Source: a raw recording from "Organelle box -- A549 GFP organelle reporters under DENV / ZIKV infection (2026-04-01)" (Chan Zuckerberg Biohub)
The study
Live A549 human lung adenocarcinoma cells, each well carrying one GFP-tagged organelle marker, were imaged in 3D every 6 h on a spinning-disk confocal, uninfected or with Dengue or Zika virus. The collection allows organelles to be compared across these conditions over time.

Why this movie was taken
It is one of 16 uninfected control fields with this marker (wells C1, C2); this one is from well C2. Left panel: GFP-tagged EEA1, a marker for early endosomes, as a maximum projection that may not span the whole cell depth. Right panel: label-free phase of the same field, one plane, reconstructed from brightfield. There are 4 frames, at 0, 6, 12 and 18 h after the first; filming began a few hours after virus was added to the infected wells. Scale 0.352 µm per pixel. GFP is reduced in size and shown with gamma 0.7 and fixed contrast, so the brightest parts can saturate. There is no correction for bleaching, drift or focus. Cells can move, divide or detach unseen between frames. Machine-predicted nucleus and membrane channels are not shown. The field was not chosen for what it shows and may be uneventful.

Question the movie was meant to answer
Without virus, what do the EEA1-GFP signal and the cells look like over 18 h, and does either change, as a baseline for infected wells?

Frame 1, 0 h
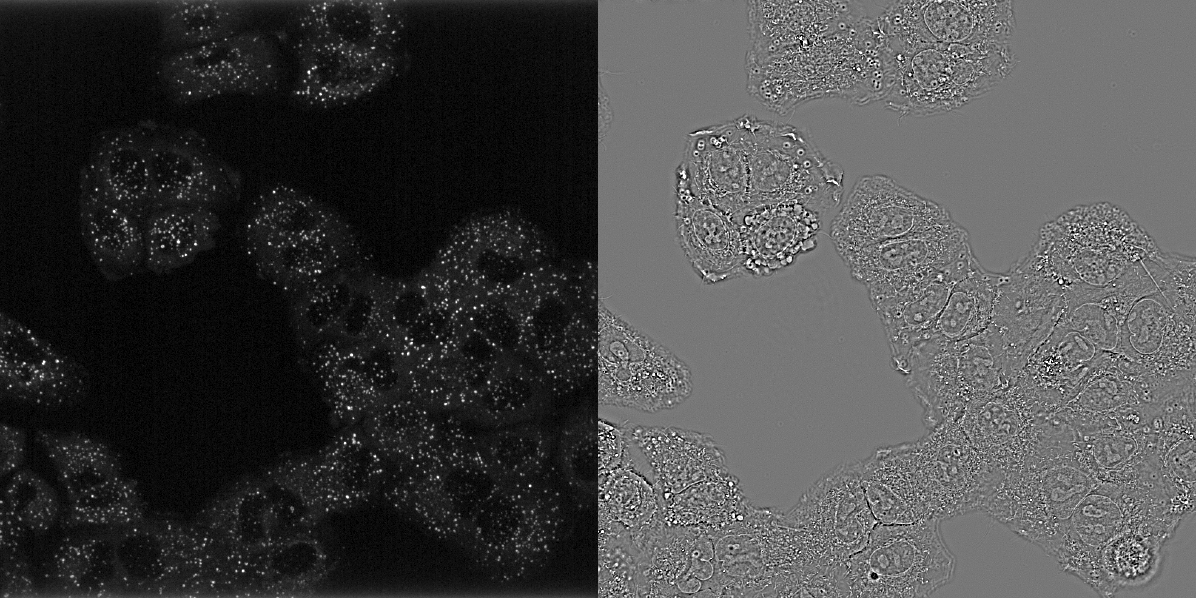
These A549 cells are running routine endocytosis, and EEA1-GFP shows where newly internalised cargo is being sorted. EEA1 is known to be a long coiled-coil tether that moves from cytosol to early endosomes by binding Rab5-GTP and the lipid PI3P; it captures incoming vesicles so that they can fuse, before cargo recycles to the surface or moves on to late endosomes and lysosomes. Both pools are probably visible here: discrete puncta are membrane-bound EEA1, and the faint haze that leaves nuclei dark is likely unbound protein. The puncta are spread through the cytoplasm toward free cell edges, sparse only in the thinnest margin and denser beside some nuclei, with no single collapsed cluster; the few over nuclei probably lie above or below them in the projection. Cells differ in how many endosomes they carry and how bright these are.

The cells form cohesive epithelial islands with open space to spread into (nearly 40% of the field), and most are flat, with clear nuclei and nucleoli. One cell in a four-cell island is packed with coarse vesicles but holds many bright EEA1 puncta. A rounded, granular cell at the edge of the large island adds no distinct EEA1 disc over the flat cells, so it may be dying or dead and lying on top of the sheet, though part of it could be above the projected depth.

Dengue and Zika are known to enter through endosomes (PMC2592694, PMC6500006), so the uninfected cells must show how much this compartment varies through growth and time alone.

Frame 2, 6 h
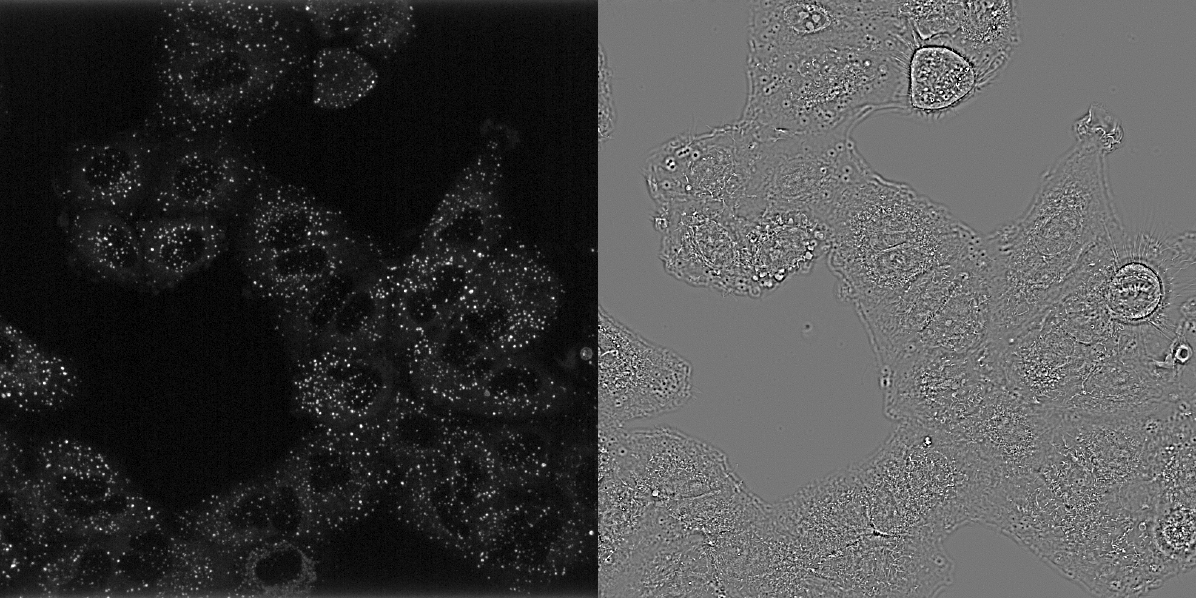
The epithelial islands are spreading and merging: over 6 h the four-cell island flattened and now meets both the cells above it and the tip of the large island, probably through lamellipodia advancing until cell contacts formed. Cell-free space falls from about 39% to 31% of the field. The island's coarsely granular cell is still attached and less granular, which argues against it dying at the start. At the top of the large island, one cell has drawn out into a taper with a ruffled or blebbing tip.

Some cells are entering or in mitosis. One rounded cell in the large island has a dark band across its middle, as a metaphase plate would, and fine radiating fibres, likely retraction fibres; EEA1 puncta lie on both sides of the band, so early endosomes persist in this probable metaphase cell, although some of the puncta may belong to neighbours overlapping in the projection. A second has rounded near the top and also carries EEA1 puncta, but its stage is unclear.

Early endosomes remain discrete and dispersed. Some cells hold brighter puncta gathered on one side of the nucleus, which may reflect cargo flow, fusion or cell shape, but across the field puncta are hardly brighter or denser than before (5.9 to 6.1 per 100 µm² of cell). The variation is therefore between cells rather than a shift of the whole population.

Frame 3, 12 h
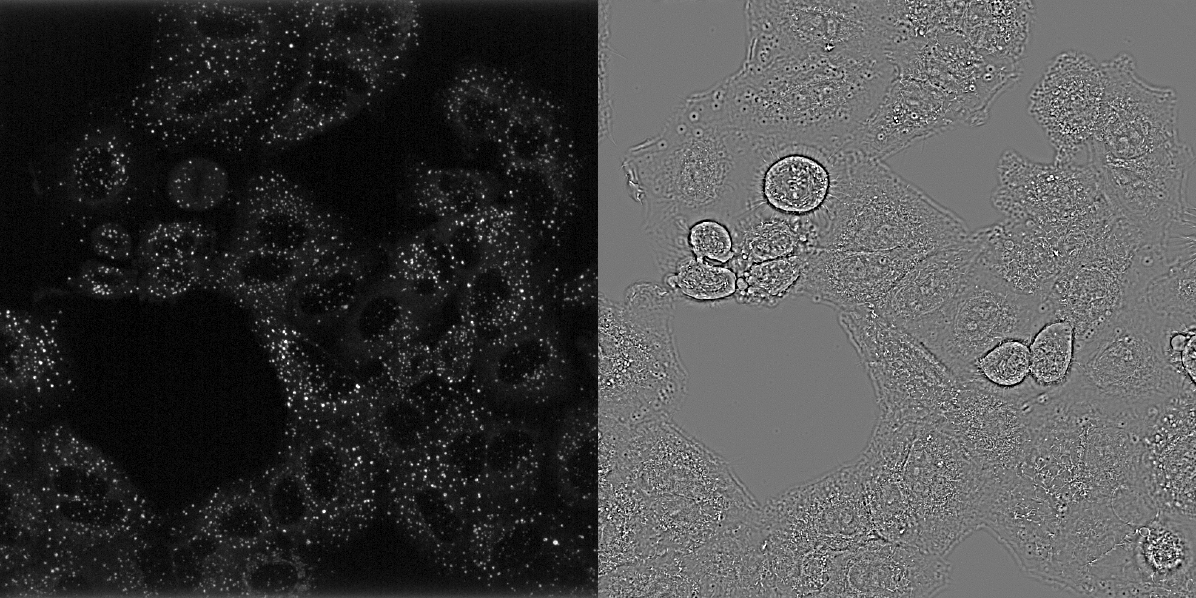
Cell division is now adding cells to the islands. The two cells that were rounded at 6 h are no longer rounded where they stood: flat cells occupy both places, as expected if they divided and respread, though the divisions fell between frames. In the former four-cell island, a pair of small, rounded, touching cells lies where one cell was, and a similar pair sits in the large island; both are probably recent daughters. Beside the first pair, two compact, vesicle-edged cells occupy the place of the coarsely granular cell, which therefore probably also divided. Each partner carries EEA1 puncta, so early endosomes seem to be shared between daughters.

A third cell of that island has rounded up. A bright line in phase matches a dark stripe across its EEA1 haze, as expected of a metaphase plate seen edge-on, with puncta on both sides. Its haze is stronger than in most flat cells and its puncta are sparser than in the other rounded cells, but their density is still within the flat-cell range. EEA1 may have partly left its membranes, but rounding also thickens the cytosol, and puncta may lie outside the projection.

Cells at the free edges have spread until a thin lamella closes off the central opening, now about 3,350 µm², and cell-free space has fallen to about 19%. Interphase endosomes remain discrete and scattered, with bright groups in some cells, including those bordering this opening, so the baseline must allow for mitosis.

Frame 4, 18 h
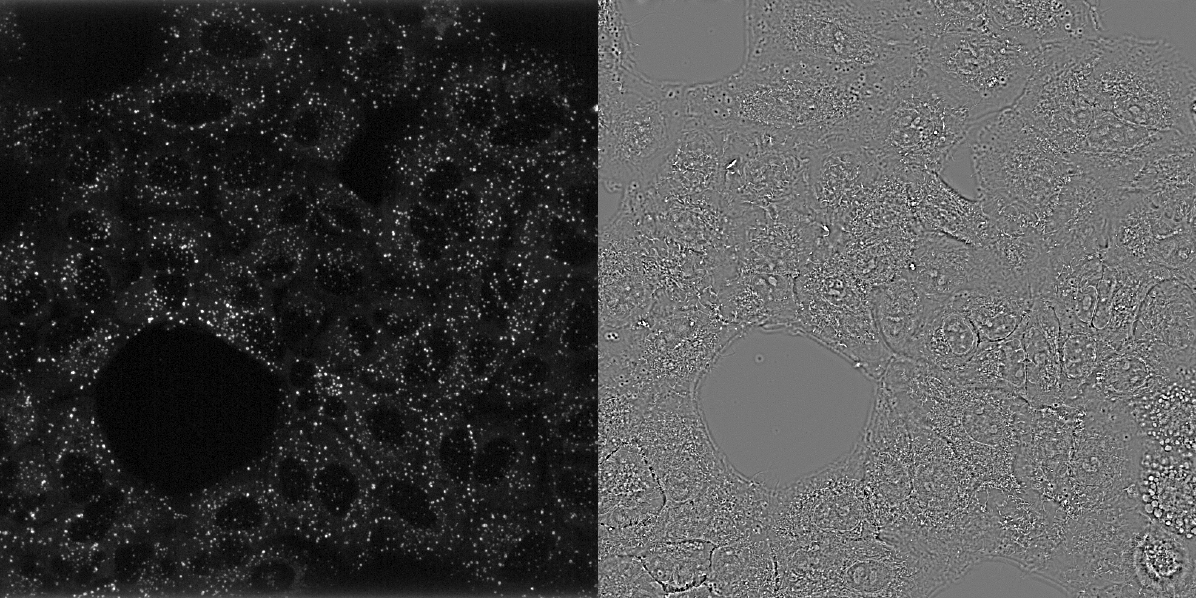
The dividing cells have rejoined the sheet. Both rounded pairs have flattened, and two flat cells now flank the place where the single rounded cell stood, probably its daughters. Where the former four-cell island lay there are now about seven nuclei, as expected if three of the four cells divided, though cells could also have moved in between frames. These cells carry discrete EEA1 puncta and no longer show a strong rounded-cell haze. That fits reversible mitotic rounding and perhaps EEA1 returning to membranes, although flattening alone would also thin the haze.

Growth and spreading have nearly closed the layer, leaving about 8% of the field free of cells. The upper gap is now a small notch, and the central opening has shrunk from about 3,350 to 2,060 µm² and become rounder. In other epithelia a contracting actomyosin cable makes gaps round and smooth, while crawling leaves a rougher edge (PMC4510701); actin is unlabelled here, so either could contribute.

Early endosomes remain dispersed. Bright puncta are roughly twice as dense just behind the rim of the opening as farther away, as they were at 12 h, so this follows those few cells rather than the final crowding. Coarsely vesicular cells at the right border, one of them already there at 12 h, are attached and have dark nuclei and ordinary EEA1 puncta, with no EEA1 rims visible on the vesicles. They may be living cells rich in lipid or lamellar-type bodies, which A549 cells can form in long culture (PMC5085087). The rounded granular cell below them, present since the start, may be dying or dead. The uninfected baseline is thus persistent punctate EEA1, varying between cells as the layer fills.

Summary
EEA1 tethers incoming vesicles at Rab5- and PI3P-bearing early endosomes, where cargo is sorted for recycling or degradation. In these uninfected A549 cells, that compartment stayed punctate and dispersed while the islands grew into a nearly continuous sheet, cell-free space falling from about 39% to 31, 19 and 8% of the field. At 0 h, flat cells in separate islands carried many EEA1 puncta over a faint haze that left nuclei dark. By 6 h the islands had spread and begun to merge. One rounded cell showed a plate-like band, probably metaphase, and another had rounded; both held puncta. At 12 h both places held flat cells. Two rounded pairs, probably new daughters, carried puncta, two vesicle-edged cells had replaced a coarsely granular one, and another rounded cell, probably in metaphase, was hazier with sparser puncta than the other rounded cells. By 18 h these cells had flattened, the former four-cell island had about seven nuclei, and the central opening was smaller and rounder. Spreading and division together probably filled the space. Cargo was not labelled, so endocytic flux is inferred.

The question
The movie answers this partly. Interphase cells keep discrete, scattered EEA1 puncta in all four frames, with no sheet-wide collapse, clustering or dispersal. Detected puncta rise from about 1,600 to 2,700, mostly because cells cover more of the field: their density is 5.9, 6.1, 5.9 and 6.6 per 100 µm² of cell. Median punctum brightness rises only about 8% on the display scale, and neither it nor the haze shows a progressive loss, so strong bleaching is unlikely. Three other uninfected fields show puncta density rising 23 to 33% over the same 18 h, so a modest rise with crowding belongs to the baseline. The cells themselves change clearly: islands merge by 6 h, rounded cells appear at 6 and 12 h, and the sheet is nearly closed at 18 h. Infected wells should therefore be compared at matched density, with rounded and vesicle-rich cells scored separately. Whether each cell gains endosomes, or the projection merely captures more of thicker, crowded cells, remains unsettled without whole-depth imaging and counts per cell.

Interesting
1. Two probable metaphase cells differ in EEA1: one at 6 h has about 10 puncta per 100 µm², one at 12 h about 6, with a clear dark stripe in its haze at the plate. Broad mitotic stage alone would not explain this. In other cells, Rab5 endosomes on the spindle carry less EEA1 than those in the mitotic cytoplasm (PMC6163544), so spindle orientation and projection depth could matter. Confidence is low: two cells, and neighbours overlap the first. Image every few minutes through full depth with a DNA marker and a second endosome marker.

2. The central opening shrinks from about 3,350 to 2,060 µm² between 12 and 18 h and becomes rounder, and bright puncta are roughly twice as dense just behind its rim at both times. A tensed actin rim could be closing it, and edge cells may traffic more. The shape change and enrichment are clear, but the enrichment comes from a few cells and is not seen consistently along every free edge; both causes are guesses. Label actin and myosin, inhibit myosin, and measure cargo uptake by distance from the edge.

3. Coarsely vesicular cells look unwell but may not be. The granular cell of the small island was replaced by two, probably its daughters, and attached vesicular cells at the right border, as in other uninfected fields, keep ordinary EEA1 puncta. They may store lipid or lamellar-type bodies. The separate rounded granular cell near the lower right, seen in every frame, adds no clear EEA1 disc and may be dying or dead. Confidence is moderate for the division and low for the vesicles' identity. Use faster imaging with lipid, caspase and membrane-integrity dyes.

